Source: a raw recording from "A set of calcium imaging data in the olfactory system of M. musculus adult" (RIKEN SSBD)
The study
The authors use in vivo two-photon GCaMP imaging of sensory neurons, their axon terminals in glomeruli, and mitral/tufted (M/T) cells, comparing activity during nasal airflow and during odors at several dilutions.

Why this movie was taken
It is one trial of a concentration series (blank, 1:8100, 1:2700, 1:900, 1:300) in a tracheotomized mouse; this is 'Pna' (probably phenethylamine) at 1:900, both read from the file label. GCaMP3 (brighter when calcium rises) is in olfactory bulb M/T cells, probably their dendrites in glomeruli (inferred). Artificial sniffing is about one cycle per 0.6 s (inferred). Both panels show the same 509 x 24 µm strip, 0.66 µm per displayed pixel. Top: fluorescence, lightly smoothed. Bottom: dF/F against the mean of 48-53 s, 4 µm blur, detector offset not subtracted: black no change, red +30%, yellow +80%, white +150% or more, blue -25%, cyan -50%. 207 frames, 0.106 s apart, each the mean of 3 scans, cover 48.0-69.8 s of a 73 s recording. No motion or bleaching correction. Stimulus times are not recorded; odor onset near 55 s is inferred from sampled trials of the series.

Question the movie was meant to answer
Does M/T fluorescence change during this odor trial, and if so when, where along the strip, in which direction, and with any relation to the sniff cycle?

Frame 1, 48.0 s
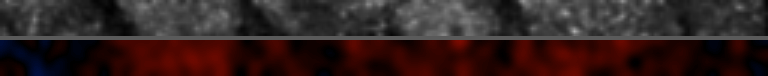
Mitral and tufted cells are the output neurons of the olfactory bulb. Each sends a dendritic tuft into a glomerulus, where it is excited by axons of sensory neurons sharing one odorant receptor and shaped by local inhibitory neurons. GCaMP3 reports calcium entering these cells, probably here in the tufts, as they depolarize and fire. The fluorescent neuropil forms about six patches separated by dark gaps, which are probably neighbouring glomeruli and the cell-rich or vascular borders between them.

Because the mouse is tracheotomized, artificial sniffs draw air through the nose independently of its breathing. In other work airflow alone evoked responses in sensory axons of about half of all glomeruli (PMC13116878), so the trial asks whether the odor adds to, suppresses or retimes any such rhythm in each glomerulus.

The system is now in its pre-odor state, about 7 s before the inferred onset, but it is not uniform. Calcium signal is above the baseline mean by about 10% in the second patch, 7% in the fourth and fifth and 4% in the third, while the first sits at baseline. That pattern suggests glomeruli caught at different sniff phases or driven by different amounts. One frame cannot establish a rhythm, and uncorrected bleaching or tissue motion could contribute.

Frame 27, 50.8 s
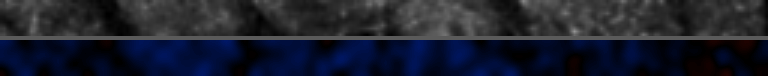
The M/T dendrites rise and fall in calcium together about every 0.6 s, well before the inferred odor onset, which fits glomeruli already driven by each artificial sniff. Four full swings are complete and a fifth is in its trough at 50.8 s. The second and fourth patches swing most, from about -10% to +10% around the baseline mean; the first and third swing about half as much and the fifth slightly less. This regular return argues against bleaching as the main cause.

The swings are shared, so my earlier suggestion of different phases or drives needs narrowing: the second to fifth patches keep nearly the same time. The first is the exception. At 49.8 s it reaches its crest of about +8% while the second is already past its own, and on average it trails by about 0.06 s, roughly half a frame. Later receptor input or slower local circuitry could cause such a delay.

Sideways tissue movement is too small to explain the swings, because the neuropil stays in place to within about 0.2 µm. Small focus changes with each sniff cannot be excluded.

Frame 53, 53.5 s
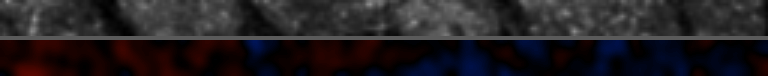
The M/T dendrites keep cycling in calcium once per sniff with no sustained odor-like change, as expected before the inferred onset. Crests come near 51.0, 51.6, 52.1, 52.8 and 53.4 s, a period of 0.60 s. The second and fourth patches again swing between about -10% and +10%, the first and third between about -6% and +6%. The first still trails: at 51.7 and 53.5 s it is near its crest while the second is already falling.

This regularity strengthens the case for a common airflow drive with glomerulus-specific amplitude and one clear delay, probably reflecting different receptor inputs and local circuitry. The lows need not mean inhibition, because the baseline averages peaks and troughs.

The fifth patch behaves differently. Its sniff pulse is about half as large as the fourth's, and its mean level slips from about the baseline mean to 3-4% below it. A slow fall in resting input, drift or bleaching could cause this, and it means the fifth's baseline is not perfectly steady.

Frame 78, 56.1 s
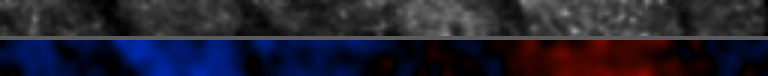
The M/T dendrites complete four more shared sniff cycles, then the glomeruli diverge in a way that is probably the first odor effect. Crests fall near 53.9, 54.6, 55.2 and 55.8 s, so the airflow rhythm passes the inferred onset at about 55 s without a break, and the fifth patch stays close to baseline at each crest.

At 56.1 s the first, second and third patches are in their usual trough, at about -5%, -12% and -5%. The fifth should be low as well, since its small airflow pulse trails theirs by only about 0.02 s or less, yet it has risen to about +8%. The fourth, also normally in its trough, is already back at baseline.

If this is odor, receptor neurons feeding the fifth glomerulus are probably beginning to excite its M/T cells at the start of a new inhalation. The second's dip barely exceeds its earlier troughs, so it needs no odor-driven inhibition. One frame cannot show that the fifth's rise will persist, but bleaching or a uniform focus shift would not easily produce opposite changes.

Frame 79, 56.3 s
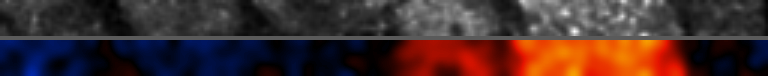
The M/T dendrites of the fifth glomerulus are now strongly excited, almost certainly by the odor. Their calcium signal climbs from about +8% to +46% over baseline within one frame, about 0.1 s, well beyond the +7% ceiling of their earlier airflow swings. The fourth goes from baseline to about +18%, nearly twice its largest earlier crest, while the first and second stay slightly low and the third and sixth are close to baseline.

The rise fills the fifth patch and stops at its borders, as expected if receptor neurons of one type excite the tufts sharing that glomerulus, probably amplified by coupling among sister cells. The fourth's rise starts on its normal sniff upstroke, so it may combine airflow with a weaker stimulus-driven input. The same bright spots intensify in place, so tissue motion is an unlikely cause.

The second patch is already recovering, from about -12% to -5%, as it does after every airflow trough.

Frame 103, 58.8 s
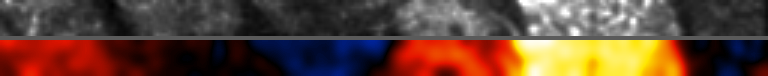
The M/T dendrites of the fifth glomerulus peak on the second odor sniff and then lose height with every further sniff. Their calcium signal reaches about +89% on the first, +126% at 57.0 s, then +122%, +109% and about +99% by 58.8 s, with troughs falling from +94% to +71%. Receptor input is renewed by each sniff, while its strength or the cells' reply fades. Prolonged odor can adapt receptor neurons (PMC4585128), and bulb output can also decline under stable input (PMC8474650); this movie cannot separate the two.

The fourth pulses between about +6% and +31% without fading. In the blank trial of this series it rises by a similar amount, so air-stream switching or residual odor may drive it.

The first is recruited gradually, with sniff crests of about +1%, +13%, +21% and at least +22%. The third settles about 5% below baseline with almost no pulse, and the second dips slightly while still pulsing. Lateral inhibition or less receptor input could cause that; other imaging found most M/T suppression matched by reduced glutamate input (PMC8059884).

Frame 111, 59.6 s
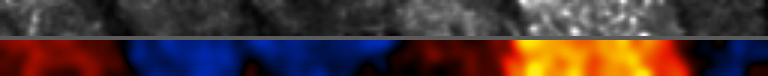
The M/T dendrites ride a clear sniff rhythm on top of a sustained but fading odor response. The fifth glomerulus falls from about +99% at 58.8 s to +66% at 59.1 s, returns only to +91% at 59.3 s and drops to +59% by 59.6 s, continuing its sniff-by-sniff decline. The fourth cycles in step between about +7% and +30%. This cycle of just under 0.6 s supports receptor input renewed by each sniff. The fifth never nears baseline, probably because of strong input and slow calcium and GCaMP3 decay.

The first glomerulus peaks about 0.1 s later, at 58.9 and 59.4 s, with crests of about +24% and +27%, and stays above +10% even in its trough. It is therefore a real elevation rather than only a larger airflow peak, and its delay behind the fourth is about twice what it was before odor.

The second still pulses, between about baseline and -12%, and the third stays 5-9% below baseline. Such lowered levels fit lateral inhibition or reduced receptor input, although bleaching could contribute.

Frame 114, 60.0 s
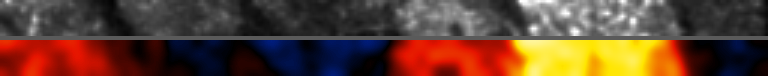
The next sniff re-excites the M/T dendrites, again in a glomerulus-specific order. The fourth glomerulus climbs from about +11% at 59.7 s to +24% at 59.9 s and +29% at 60.0 s. The fifth rises over the same frames, from about +62% to +86%. The first is still low at 59.9 s and reaches about +25% only at 60.0 s, so its lag of about 0.1 s repeats during odor, probably set by the timing of its receptor input or by local inhibition.

This upstroke comes about 0.6 s after the last, as a sniff-locked drive should. The fifth is so far below its previous crest of about +91%, in line with the fall on each earlier sniff, while the fourth matches its own. That contrast fits adaptation in the strongly driven pathway, in its receptor neurons or through presynaptic inhibition, rather than weaker sniffs, which should lower both.

The second recovers from about -12% to baseline and the third barely changes, so any suppression lowers the second's sniff input without abolishing it.

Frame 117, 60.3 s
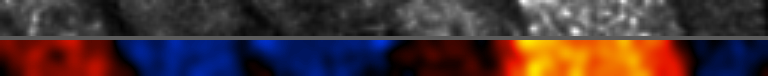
The M/T dendrites pass the sniff peak and their calcium decays, each glomerulus on its own schedule. The fourth falls first, from about +29% at 60.0 s to +5% by 60.3 s. The first holds near +25% until about 60.2 s before dropping to roughly +15%, so its lag holds on the falling phase too, perhaps because its receptor input arrives later or outlasts the fourth's.

The fifth declines from about +86% to +55% without a further rise, so its peak was complete and continues the run of shrinking crests since 57.0 s. Both its crest and its trough are lower than on the sniff before, while the swing between them, about 30%, is not much larger than the fourth's 24%. Most of its odor response is thus a sustained elevation that is fading, carrying a modest sniff pulse.

The second returns to about -12% and the third to -9%, consistent with lowered but persistent airflow cycles rather than new suppression.

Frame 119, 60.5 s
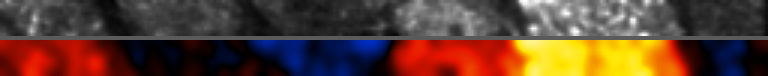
The next sniff drives the M/T dendrites up again, about 0.6 s after the previous upstroke. The fourth glomerulus climbs from about +5% to +16% at 60.4 s and +27% by 60.5 s, while the fifth rises from +55% to roughly +80%. The first does not change until 60.4 s and then rises to about +22%, so its lag of one frame recurs, probably reflecting later receptor input or local inhibition.

The fifth has nearly regained its previous crest of +86%, so its fading is slower than in the first odor sniffs, although this pulse may still be rising.

The second recovers from about -12% only to baseline, as it did last cycle. That swing of about 12% compares with roughly 17-20% before odor. Bleaching would lower the level without shrinking the pulse this much, so weaker airflow drive or inhibition is more likely. The third barely recovers.

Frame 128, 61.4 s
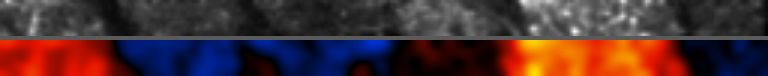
The M/T dendrites complete one more sniff cycle and begin leaving the next, while the odor response shifts slightly between glomeruli. The fifth glomerulus peaks near +83% at 60.6 s, falls to about +52% at 60.9 s, regains only +75% at 61.1-61.2 s, then drops to about +47%. Crest and trough both keep sinking, so the response is still eroding, through adaptation or presynaptic inhibition.

The first does the opposite: its peaks reach about +36% at 60.7 s and +38% at 61.2 s, above its earlier +24-27%. It stays high as the fourth falls from about +27% to near +5%, so its lag persists. Slowly building receptor input or less inhibition could explain this; whole-strip bleaching could not raise it.

The second swings from baseline to about -11%, up to +2% and back to -10%, much as on earlier odor sniffs. It is therefore held slightly low without being silenced, whereas the third stays 3-8% below baseline throughout.

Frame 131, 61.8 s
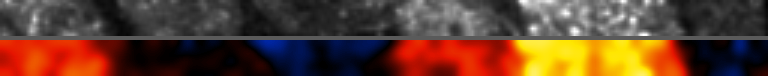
Another sniff drives the M/T dendrites up, about 0.6 s after the last upstroke, and the lag between glomeruli shows clearly. The fourth begins rising by 61.5 s, from about +4% to +10%, while the first is still falling from about +26% to +20%. The fourth then jumps to about +25-27% by 61.7-61.8 s and nearly levels off, whereas the first is still climbing, to about +35% at 61.8 s. Later receptor input or local inhibition could set this delay.

The fifth waits near +48% until 61.5 s, then reaches about +74%, close to its 61.1 s peak. Over the last three cycles its crests and troughs have sunk by similar amounts, leaving a pulse of about 25% on each sniff. The sustained component is thus fading while each sniff still adds a similar increment, which makes progressive receptor-neuron adaptation a less complete explanation, though this peak may be unfinished.

The second again recovers from about -10% to baseline, but the third stays about 4% below it, still consistent with inhibition, reduced input or bleaching.

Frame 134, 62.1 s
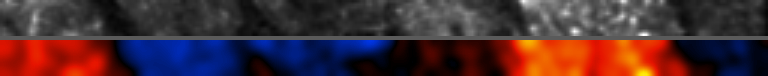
The M/T dendrites relax after the sniff peak, and the order of their decay helps explain the first glomerulus's lag. The fourth falls from about +27% at 61.8 s to +20% at 61.9 s and near +4% by 62.1 s. The second starts down over the same step, from baseline to about -13%. The first holds near +35% until 62.0 s and is still about +25% at 62.1 s. All share one sensor, so the fourth's faster fall suggests that slow GCaMP3 decay alone does not hold the first up; its calcium entry probably continues longer, through later receptor input or weaker inhibition.

The second keeps time with the fourth despite lacking a clear excitatory odor response, which fits a shared airflow drive.

The fifth drops from about +74% to +41%, so its peak was complete and roughly matched that at 61.1 s. Its trough is lower than the last, at about +47%, so the sustained part of its response keeps fading. The third falls back to about -7%.

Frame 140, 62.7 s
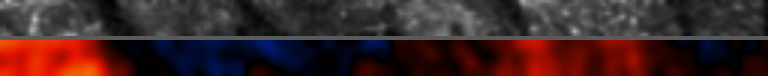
The fifth glomerulus's M/T dendrites lose most of their odor response within one sniff cycle, probably because odor delivery has ended, although its timing is not recorded. They barely pulse at 62.3 s, reaching only about +46% where earlier sniffs gave +75%, then fall to roughly +14% by 62.7 s, about 6.5 s after the response began. This steep fall also suggests that the earlier plateau needed continuing calcium entry, not just slow GCaMP3 decay.

Airflow evidently continues, because the fourth still jumps to about +25% at 62.3-62.4 s and returns to near +4%. Its sniff pulse is only moderately larger than before odor, but it rides on a raised floor, so airflow explains the pulse better than the elevation.

The first climbs to about +51% at 62.4-62.5 s, its largest response yet, keeping its lag and remaining near +32% at 62.7 s. The second peaks at about +7%, near the top of its odor-period crests, and the third briefly nears baseline. Release from inhibition as the fifth quiets could explain these gains, which bleaching cannot; odor-offset excitation is another possibility for the first.

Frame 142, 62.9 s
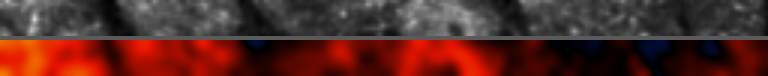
The next sniff drives the airflow-responsive M/T dendrites up without the fifth glomerulus, and some now overshoot. The second climbs from about -3% to +21%, roughly twice its largest pre-odor crest, and the third reaches about +11%, slightly above its own. This is more than a return to the pre-odor rhythm. It fits release from inhibition as the odor ends, or rebound of receptor input or M/T excitability, and it makes bleaching a poor explanation for their earlier lowering.

The fifth falls through the same upstroke, from about +14% to near baseline, so its earlier pulses probably depended on odor carried in each sniff. A shared focus shift fits poorly with this opposite change.

The fourth rises from about +4% to +24%, still far above its pre-odor ceiling of about +10%. Its elevation therefore outlasts the fifth's response, and airflow alone at the pre-odor level does not account for it.

The first stays near +35% without a clear new rise, consistent with its usual lag.

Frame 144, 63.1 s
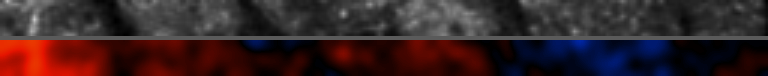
The airflow-driven M/T dendrites relax from their sniff peak, while the fifth glomerulus keeps losing calcium and slips just below baseline. The fourth eases from about +24% to +19% at 63.0 s, then drops to roughly +8%. The second holds near +20% for one frame before falling to about +8%, in step with the fourth, as a shared airflow drive predicts.

The fifth is at about -3% at 63.0 s, while the second and fourth are still high, and at about -5% by 63.1 s. That is no deeper than its pre-odor troughs, so it is not yet a clear undershoot. What has changed is its timing: it falls straight through its neighbours' crest without a pulse. Receptor-neuron adaptation or local inhibition could hold it down as odor-driven calcium drains away. Uniform bleaching fits poorly beside the second's high peak.

The first only slips from about +35% to +25% after a very weak pulse, so its elevation is probably a slowly fading odor or offset response.

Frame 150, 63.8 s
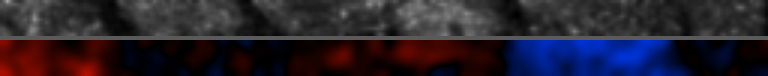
The fifth glomerulus's M/T dendrites sink clearly below their pre-odor level while their neighbours run a full sniff cycle. Their calcium signal slides from about -5% to -14%, twice as deep as any pre-odor trough, with almost no pulse at any sniff phase, so an airflow trough cannot explain it. This is probably a post-odor suppression: adapted receptor neurons may have withdrawn tonic input, or local inhibition or afterhyperpolarization may be silencing the tufts. The drop stops at the glomerulus's borders, unlike a shared focus shift or uniform bleaching.

Airflow drive continues, with the fourth rising from near baseline at 63.2 s to about +22% at 63.6 s, then falling to +6%. The second moves with it, from about baseline to +19% and back, and the third reaches about +13%. Both still exceed their pre-odor crests, so their rebound has lasted a second sniff.

The first falls to about +10% at 63.3 s, one frame after the fourth's trough, then pulses to +20% and returns to +11%. Its elevation is shrinking, leaving a sniff-driven rhythm on a raised level.

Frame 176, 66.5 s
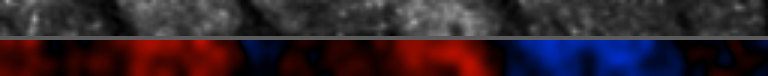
The M/T dendrites of the fifth glomerulus stay suppressed while the rest of the strip settles toward its airflow rhythm. The fifth holds between about -11% and -16%, more than 3 s after it crossed baseline. Its sniff pulse, never large, is now only about a third of its pre-odor size. Such persistence fits lasting receptor-neuron adaptation or local inhibition better than a brief afterhyperpolarization.

The other glomeruli pulse every 0.6 s, with crests near 64.1, 64.7, 65.3, 65.9 and 66.5 s. The fourth's crests ease from about +19% to +15%, still above its pre-odor +10%. The second's are about +15%, +9%, +9%, +11% and +13%, with troughs of -4% to -9%, so its rebound has largely given way to the pre-odor range.

The first still crests near +21% at 64.2 s, strongest along one bright process at about +31%, then near +13%, +9% and +7%, and dips below baseline by 66.2 s. Its odor or offset drive is therefore ending. Its delay behind the fourth has also shortened to about 0.03 s, less than before the odor.

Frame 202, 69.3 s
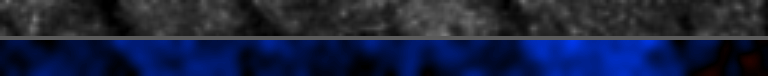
The M/T dendrites outside the fifth glomerulus have returned to their shared airflow rhythm, while the fifth stays suppressed. Crests recur near 67.1, 67.7, 68.3 and 68.9 s. Over these cycles the second runs between about -11% and +8%, close to its pre-odor swing, and the first between about -5% and +8%. The first now dips slightly below baseline with its neighbours on every sniff, so its odor or offset drive has probably ended.

The fourth's crests ease from about +13% to +7%, with troughs near -5% to -8%, well below its odor-period troughs of about +5%. Its whole level, not just its crest, had therefore been raised during the stimulus, and that elevation has taken several seconds to drain away.

The fifth stays between about -10% and -15%, over 6 s after crossing baseline, without clear recovery and with only a faint sniff pulse. Receptor-neuron adaptation or local inhibition remains likely. Bleaching of the brightest glomerulus could contribute to this lasting loss, but would not readily explain its continued fall after it had dimmed.

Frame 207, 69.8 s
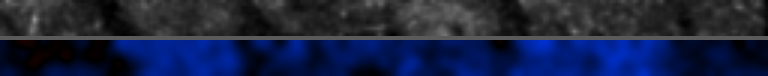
The M/T dendrites complete one last airflow-driven pulse, well after the odor response. From a shared low at 69.3 s the fourth glomerulus reaches about +8% at 69.5 s and is back to -9% at 69.8 s, the same sniff cycle that ran before the odor and at a similar size. The circuit's response to air alone has thus survived the stimulus in this glomerulus.

The first starts up in the same frame but holds near +7% at 69.5-69.6 s and is still positive at 69.7 s, when the fourth has fallen below baseline. A delay therefore remains without odor, as it did beforehand, but over these late cycles it averages only about a third of a frame. Part of it is probably built into the first's receptor input or local circuit, and part was added during the odor.

The second reaches only about +2%, then drops to -13%, a slightly low cycle that weak drive on this sniff or late bleaching could explain.

The fifth lifts from about -15% to -10% and falls back to -14%. A weak sniff pulse persists beneath its suppression, although some lasting loss to bleaching is possible.

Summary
Mitral and tufted (M/T) dendrites in each glomerulus combine receptor-neuron input with local inhibition. Before odor, most glomeruli pulsed together every 0.60 s, probably driven by airflow, by about ±10% in the second and fourth and half that elsewhere. At 56.1-56.3 s the fifth glomerulus's calcium signal rose abruptly, peaked near +126% at 57.0 s, then fell with each sniff to crests near +74% by 61.8 s. The fourth rose to sniff pulses between about +5% and +31%. The first built up over many sniffs to about +51% at 62.4-62.5 s. The second was lowered slightly and the third stayed about 6% below baseline. The fifth collapsed at 62.1-62.9 s, probably at odor end, while the second and third overshot their pre-odor crests for about two sniffs. It then sank to 10-16% below baseline, where it stayed to 69.8 s as its neighbours returned to the airflow rhythm. Percentages are of displayed dF/F, which the uncorrected detector offset probably makes too small.

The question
Yes. M/T fluorescence rises in the fifth glomerulus for about 6 s from 56.1-56.3 s, more slowly in the first, and moderately in the fourth; the second and third fall slightly. Most glomeruli pulse with a sniff-length period before, during and after odor. Controls limit what is odor-specific. In the blank trial the fourth rises as much (mean about +18%) and the fifth peaks near +34%, so air-stream switching or residual odor contributes; the large fifth and slow first responses appear only with odor. The fifth peaks at about +126% to +133% at all four dilutions, so its peak seems saturated by 1:8100. Odor latency and true sniff phase cannot be measured without stimulus and airflow records, and one trial per dilution cannot show reliability.

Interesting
1. The first glomerulus trails the fourth by about 0.06 s before odor, 0.11 s during it and 0.03 s afterward, so its delay is not fixed. I am fairly confident of the order, less of sizes below one frame. Odor-driven input may arrive later than airflow-driven input; glutamate imaging shows inhalation-linked input with variable onset latency (PMC8059884). Faster imaging of receptor axons and M/T tufts with recorded airflow would test it.

2. The fifth stays low for over 6 s after every odor trial, by 12-15% at the three weaker dilutions but about 8% at 1:300. The blank trial also ends about 7% low there, so bleaching or drift may explain part. Receptor adaptation or lasting inhibition could explain the rest. Longer recordings and axon imaging, then blocking presynaptic GABA-B receptors, would separate these.

3. The second and third are lowered at 1:900 and 1:300, but the second is raised at 1:2700 and 1:8100 although the fifth is at least as active there. The fifth alone is therefore unlikely to suppress them. Inhibition recruited by more glomeruli at high concentration is possible, since suppression in M/T glomeruli can grow with excitation (PMC11908152). Reduced receptor input is an alternative, as M/T suppression usually accompanied lower glutamate (PMC8059884). Imaging glutamate, or silencing short-axon cells, would test it.

